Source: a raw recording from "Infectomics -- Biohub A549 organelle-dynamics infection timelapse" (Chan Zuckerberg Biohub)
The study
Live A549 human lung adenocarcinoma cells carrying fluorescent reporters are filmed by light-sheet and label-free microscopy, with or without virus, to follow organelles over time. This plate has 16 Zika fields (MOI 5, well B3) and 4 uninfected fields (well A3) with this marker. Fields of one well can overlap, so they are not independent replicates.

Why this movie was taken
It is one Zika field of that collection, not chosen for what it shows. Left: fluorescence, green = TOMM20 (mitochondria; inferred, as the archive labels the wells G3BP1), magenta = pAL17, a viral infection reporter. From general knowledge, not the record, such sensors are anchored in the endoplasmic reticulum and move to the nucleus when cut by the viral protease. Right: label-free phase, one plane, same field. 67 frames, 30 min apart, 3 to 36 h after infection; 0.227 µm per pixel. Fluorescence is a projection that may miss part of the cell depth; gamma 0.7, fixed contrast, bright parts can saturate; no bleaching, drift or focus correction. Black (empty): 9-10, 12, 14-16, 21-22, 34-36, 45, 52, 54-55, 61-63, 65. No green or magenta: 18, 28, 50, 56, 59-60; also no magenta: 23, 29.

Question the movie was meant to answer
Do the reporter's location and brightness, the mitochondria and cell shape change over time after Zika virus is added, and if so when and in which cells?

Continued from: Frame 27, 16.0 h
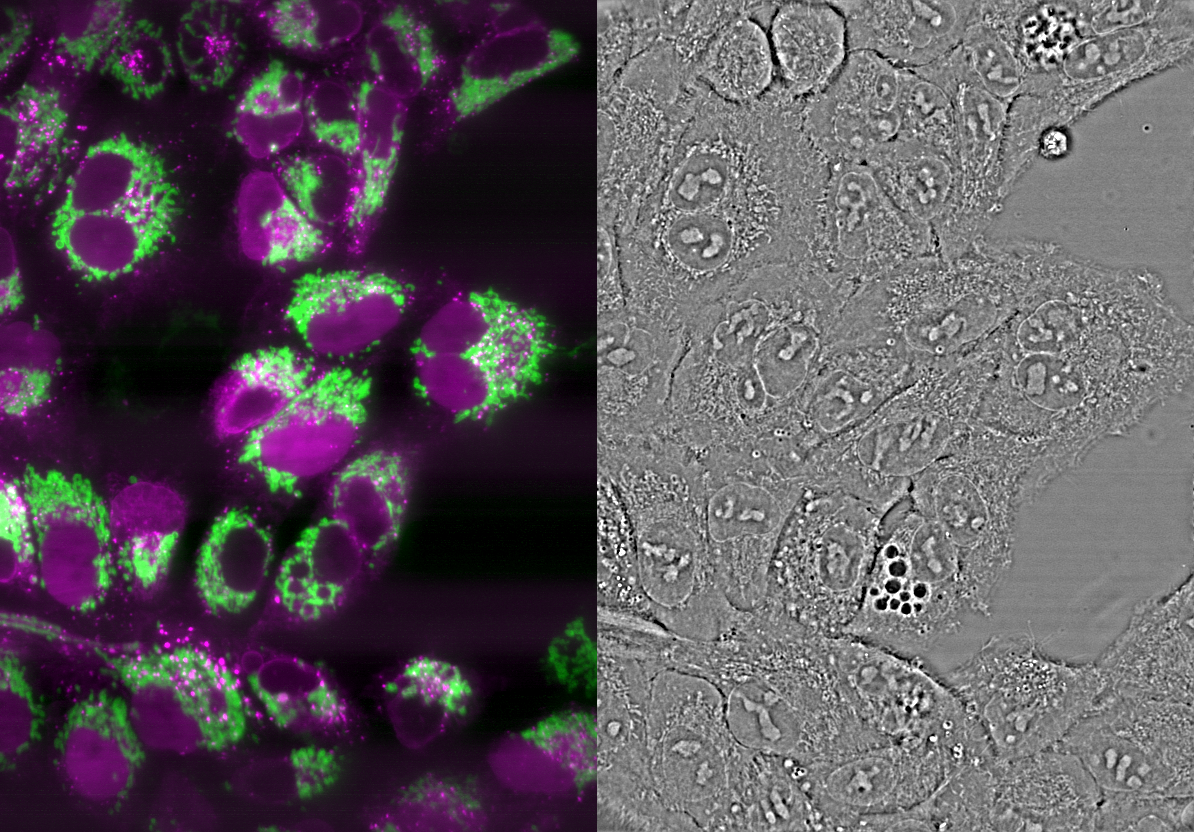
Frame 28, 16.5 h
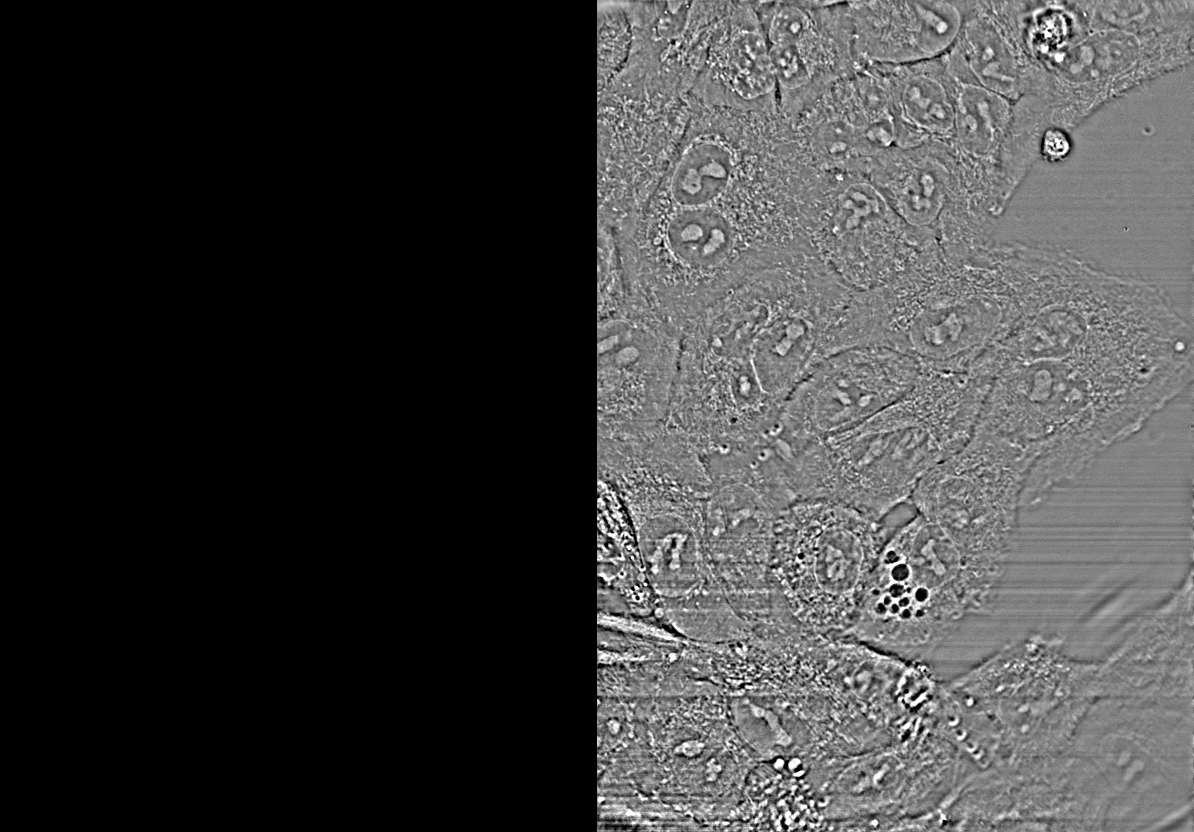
The upper-left daughters are leaving mitosis quickly. They were domed and round at 16 h, and within 30 min they have lost their bright, thick outlines and flattened while still touching along a narrow cleft. Compact nucleolus-like bodies are now visible in them. As CDK1 activity falls, cortical tension probably relaxes and adhesions re-form, while nucleoli reassemble as rRNA transcription restarts. This matches the pace of the earlier divisions, so mitotic exit is not obviously delayed at 16.5 h after virus addition.

Most neighbours stay spread with intact nucleoli, including both binucleate cells, and the vacuole or droplet cell keeps its cluster. The blebbed upper-edge cell looks more compact, with fewer distinct blebs, which could be shrinkage or another bleb cycle. Rough, high-contrast patches appear in lower and left-edge cells, but banding and defocus there prevent calling it damage. Fluorescence was not recorded, so the growing nuclear pAL17 pool and the mitochondria around the droplets cannot be followed here.

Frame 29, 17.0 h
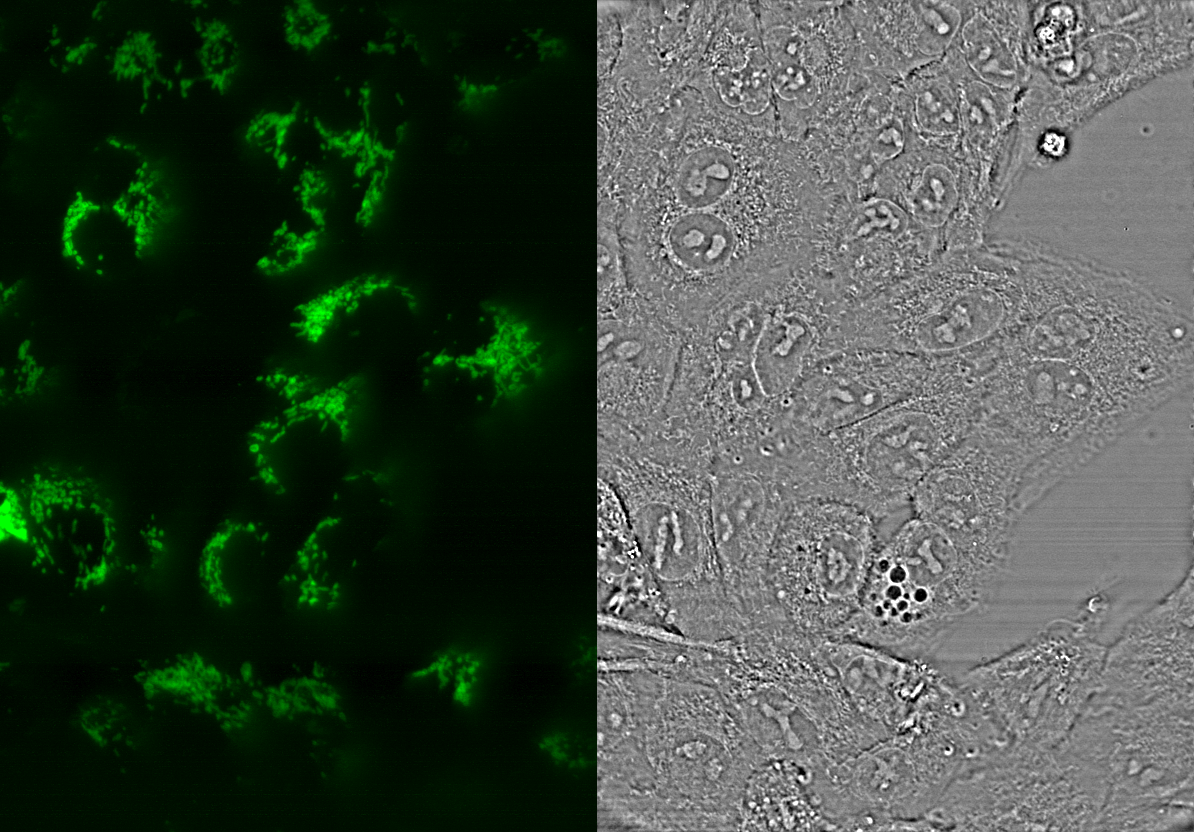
The newest daughters re-enter interphase: within about an hour of their round, paired stage, the upper-left pair shows clear nuclear envelopes and several nucleoli. One gathers its mitochondria to one side of its nucleus, while those of the other form a loose ring. Microtubule motors probably draw the scattered mitochondria back toward the centrosome.

Elsewhere, mitochondria still form crescents of short rods and granules beside nuclei, including around the left binucleate pair, with no network-wide collapse. Many have hollow outlines, as expected of outer-membrane TOMM20 in sharp focus, so these alone do not show swelling.

The left-edge cell is packed with very bright mitochondria and remains rough and narrow. I now read its roughness at 16.5 h as genuine contraction rather than defocus, though the cause is unknown.

The upper-edge cell shows large blebs again, and the droplets persist beside mitochondria. pAL17 was not recorded, so its missing signal says nothing about protease.

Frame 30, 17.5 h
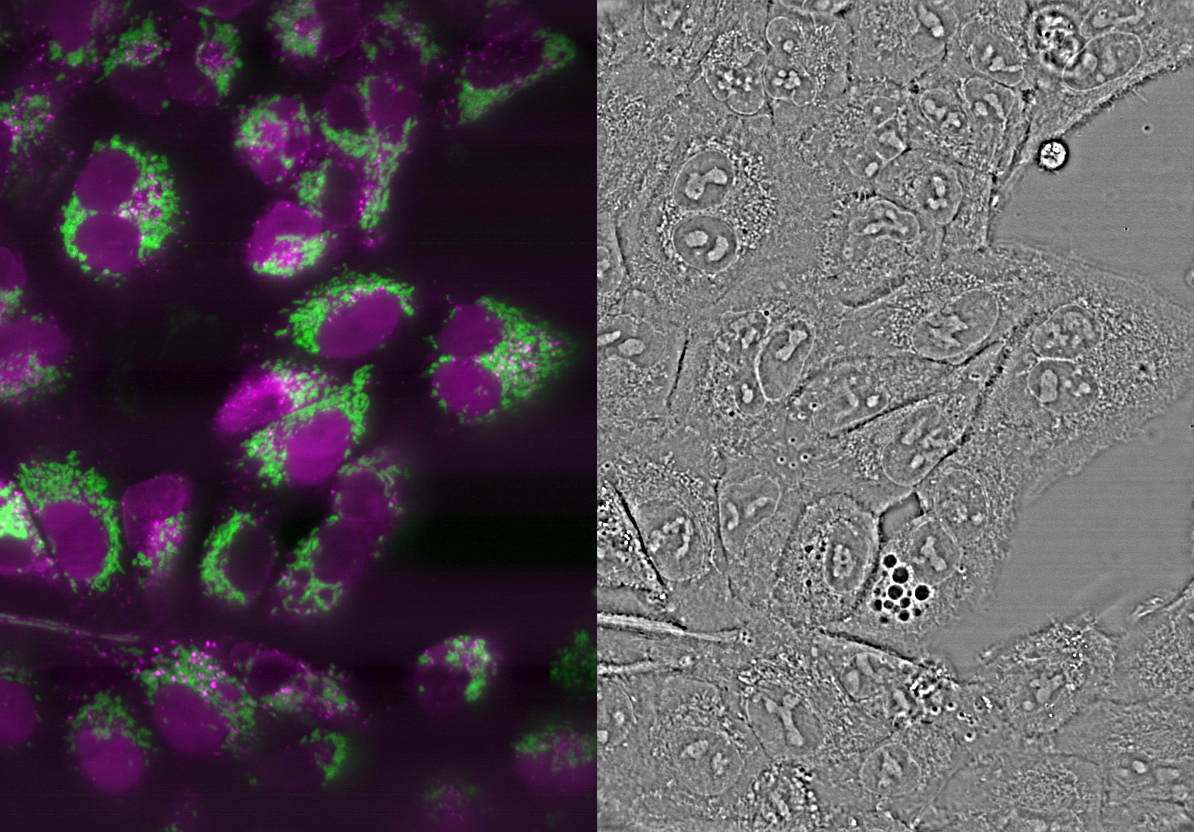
Most interphase nuclei now hold pAL17 as an even, sharp-edged pool, including both pairs in the binucleate cells. The left binucleate nuclei hold about twice the signal of their cytoplasm, against near equality until 12.5 h; slightly soft focus exaggerates the ratio, but absolute nuclear signal has risen while the cytoplasm has not. The upper-left daughters, whose nuclei were rimmed and dark at 16 h, now have dim but evenly filled nuclei of irregular outline, so nuclear reporter appeared in this lineage around mitotic exit. Viral protease is probably releasing reporter in more cells, since uninfected nuclei at this age stay at or below their cytoplasm; the gap in recording hides the exact onset. The brightest cell's compact daughter still differs from its evenly filled sister-side neighbour: its strong signal is patchy, with a dark pocket. Some nuclei near the droplet cell also remain dim.

pAL17 puncta gather among mitochondria at one side of many nuclei, probably in Golgi or lysosomes. TOMM20 shows short rods and hollow granules around nuclei, without collapse; their fuller look since 17 h is probably focal. Clefts between cells are clearer, notably beside the bright left-edge cell, suggesting local tension or retraction, though focus may contribute.

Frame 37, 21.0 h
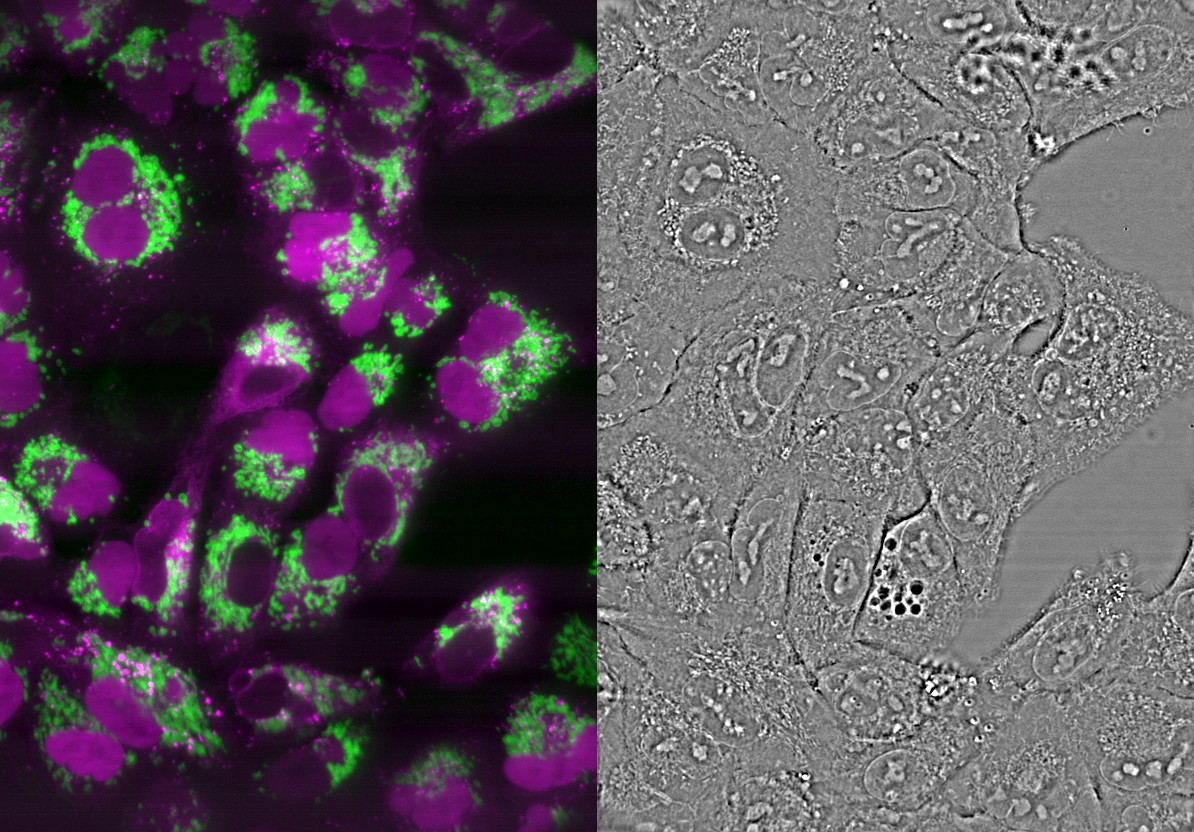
Three cells with filled pAL17 nuclei, the two flanking the bright compact daughter and the lower-left one, enter mitosis almost together. In the lower flanking cell the nuclear pool disperses by 18 h. By 18.5 h it has also dispersed in the other two as they retract and their chromosomes condense, and all three are round at 19 h with short mitochondria scattered around their chromosomes. The splits fall in the unrecorded gap, but by 21 h flat probable daughters occupy these sites.

Several daughters already have evenly filled nuclei beside regrouped mitochondria. pAL17 therefore behaves as a soluble, import-competent pool, released at envelope breakdown and re-imported within about 2 h. Some of these nuclei are lobed as soon as they are seen, as are those of the pair born at 16 h, whereas the undivided left binucleate cell keeps oval nuclei. Faulty nuclear reassembly in infected cells therefore fits, alongside pressure from the adjacent mitochondrial mass. The compact daughter's nucleus stays rimmed and dark at 18.5 and 21 h, so slow post-mitotic import is now a poor explanation and little cleavage fits; protease release evidently did not prevent mitosis in the others.

Nuclear pAL17 keeps rising: the left binucleate nuclei reach 2.4 to 3.1 times their cytoplasm at 19 h, and the nucleus just above the flanking cells brightens too. Mitochondria look more granular, without collapse.

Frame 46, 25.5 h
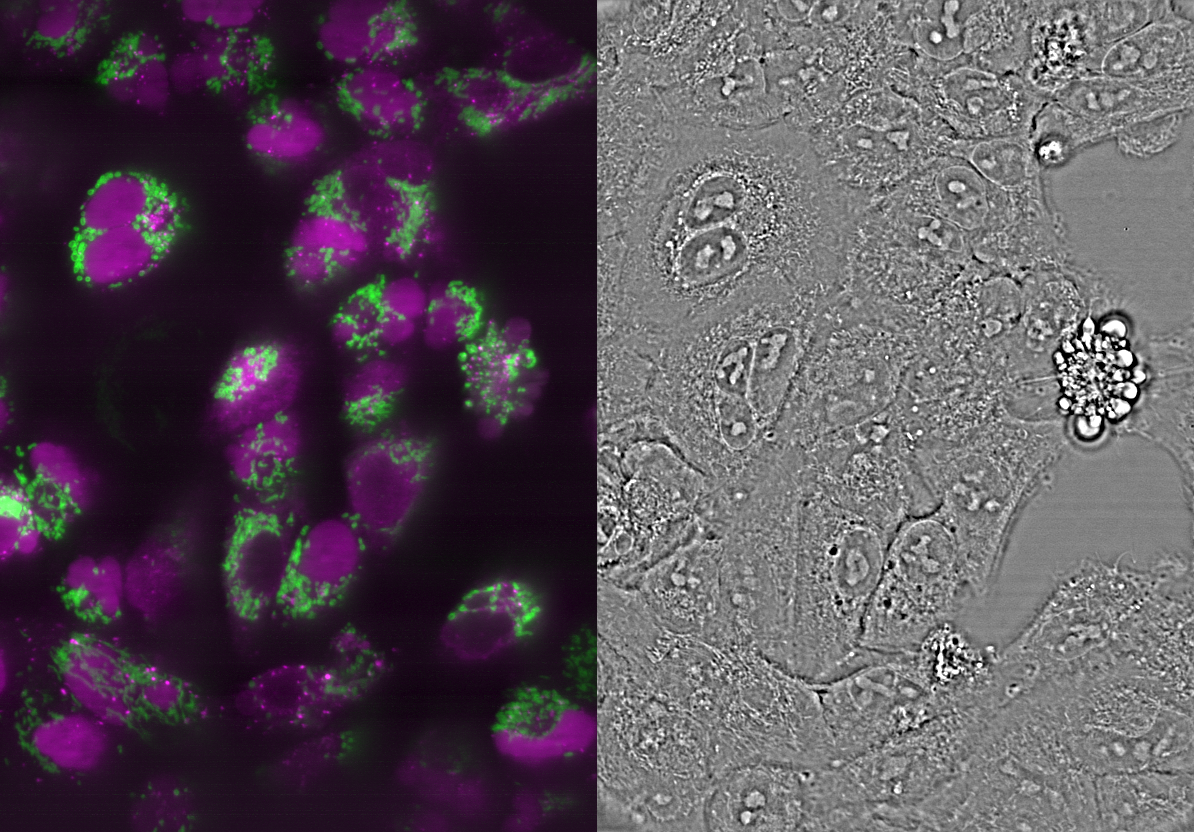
A cell collapses for the first time in this field on a scale that may mean death: the binucleate cell at the sheet's free edge is still spread at 24.5 h, then by 25.5 h is a refractile ball of large blebs on retraction fibres. Its two pAL17-filled nuclei are no longer distinct, and its mitochondria are scattered dots. Apoptosis, perhaps virus-induced, fits, but abnormal mitosis or a reversible bleb cycle remains possible.

More filled nuclei are now indented or lobed, including both sets of flanking daughters, with mitochondria packed beside them. Zika builds compartments beside the nucleus in other cells [PMC13517270], which could press on it; but the lobes are most marked in cells that divided, while the left binucleate nuclei stay oval, so faulty reassembly after division probably contributes.

The compact daughter's nucleus, rimmed and dark through 23 h, shows diffuse pAL17 at 24 and 25.5 h, when focus is softer, so late cleavage is not yet shown; the droplet cell's own nucleus is filled while its neighbour's stays dark. The bright upper nucleus is still among the brightest at 24.5 h, and the left binucleate nuclei hold their pool while their cytoplasm dims, so nuclear release is sustained. The general dimming at 25.5 h is probably focal. The large droplets shrink or disperse from 24 h.

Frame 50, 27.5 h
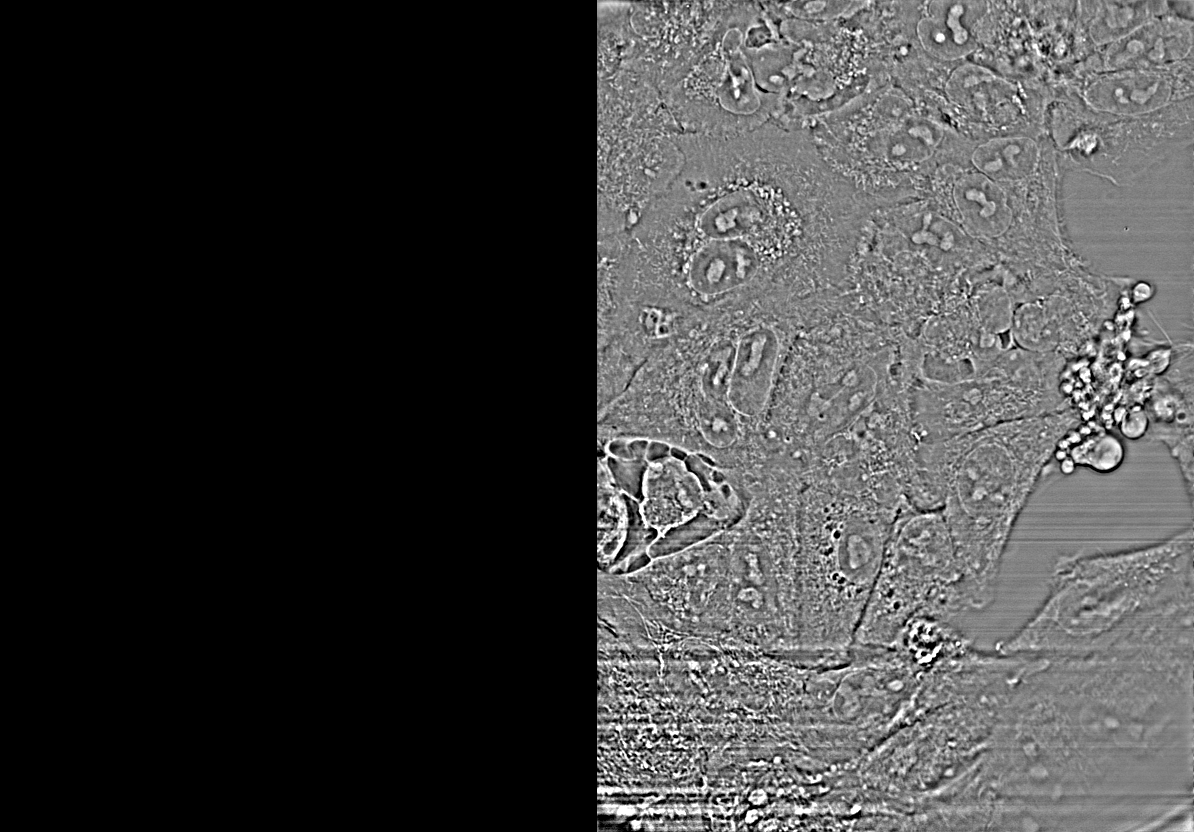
The free-edge binucleate cell stays blebbed and its organelles come apart, which makes death by apoptosis or a similar route much more likely than mitosis or a reversible bleb cycle. Its ball of blebs spreads into lobes by 26 h, its mitochondria separate as round dots in scattered clusters through 27 h, and by 27.5 h it remains a connected cluster of blebs. Zika could be the trigger, but one death does not establish that.

At the left edge, a cell becomes ringed by large clear chambers, from 26 h and strikingly so by 27.5 h, with thin membrane partitions crossing them to the surrounding sheet. Zika drives ER-derived vacuolation in other cells [PMC6971992]; retraction from neighbours, leaving membrane tethers, could look similar.

The compact daughter's nucleus is rimmed and dark again at 26.5 h, so its diffuse pAL17 at 25.5 h was probably haze, not late cleavage. Nearby filled nuclei remain filled, and several are sharply multilobed. Two dark-nucleus cells keep threaded mitochondria while the left binucleate cell has hollow granules, but the compact daughter's granules break any simple link to reporter location.

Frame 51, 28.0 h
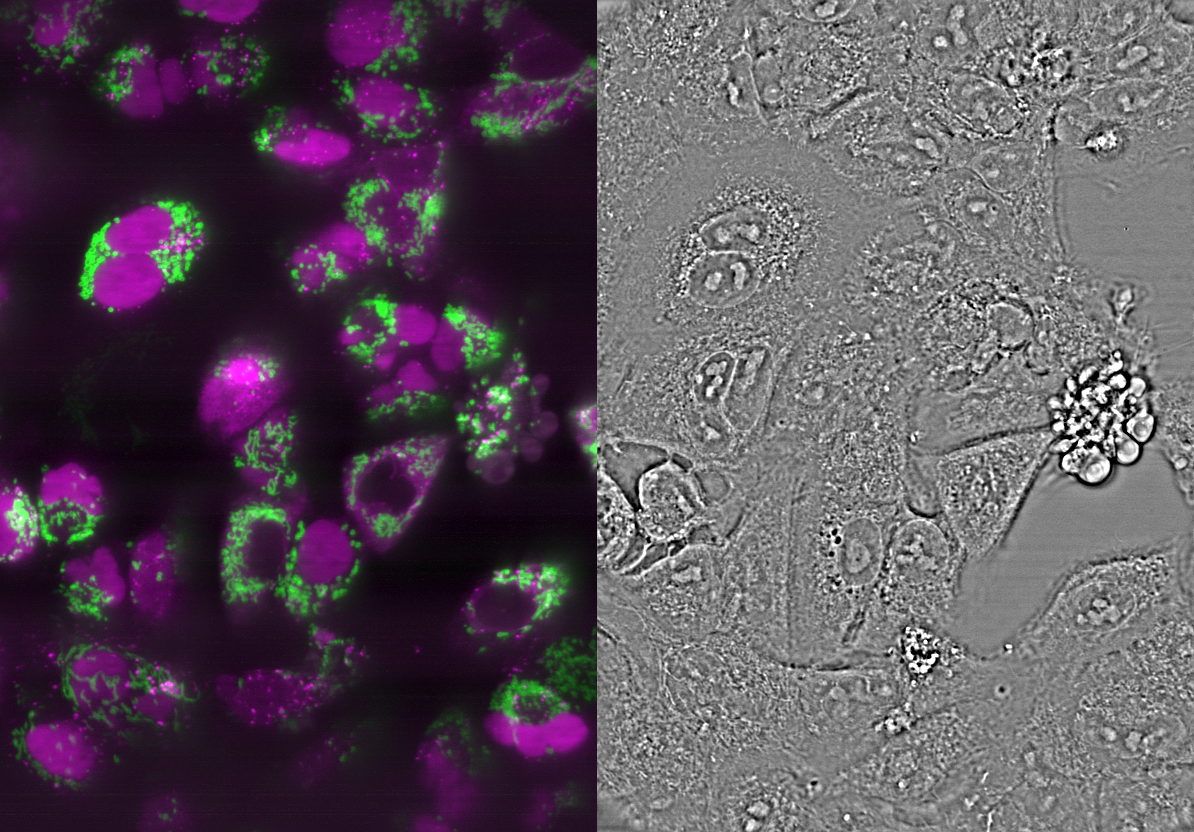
The dying free-edge cell draws its lobes into a compact cluster of round blebs. Renewed actomyosin contraction could do this. Its mitochondria are separate dots on one side, while faint, diffuse pAL17 still fills many blebs. Some membranes therefore probably still hold soluble protein, which fits apoptosis better than complete lysis, though neither is proven.

The brightest cell's compact daughter, dark-nucleated since its birth near 11 h, now shows diffuse pAL17 across its nucleus and a very bright reporter spot among its mitochondria. Earlier diffuse episodes were haze, so late cleavage still needs a sharper view.

At the left edge, the clear chambers shrink or open within 30 min as neighbouring membrane closes around the cell. Such rapid change favours fluid-filled gaps left by retraction over stable ER vacuoles.

The left binucleate cell holds even pAL17 in both nuclei among swollen-looking hollow mitochondria. The left partner of the formerly blebbed pair, which now carries small droplets of its own, and a sheet-edge cell have dark nuclei and more threadlike mitochondria, whereas the original droplet cell has a filled nucleus. A dark-nucleus cell with ring-like mitochondria nearby is again an exception.

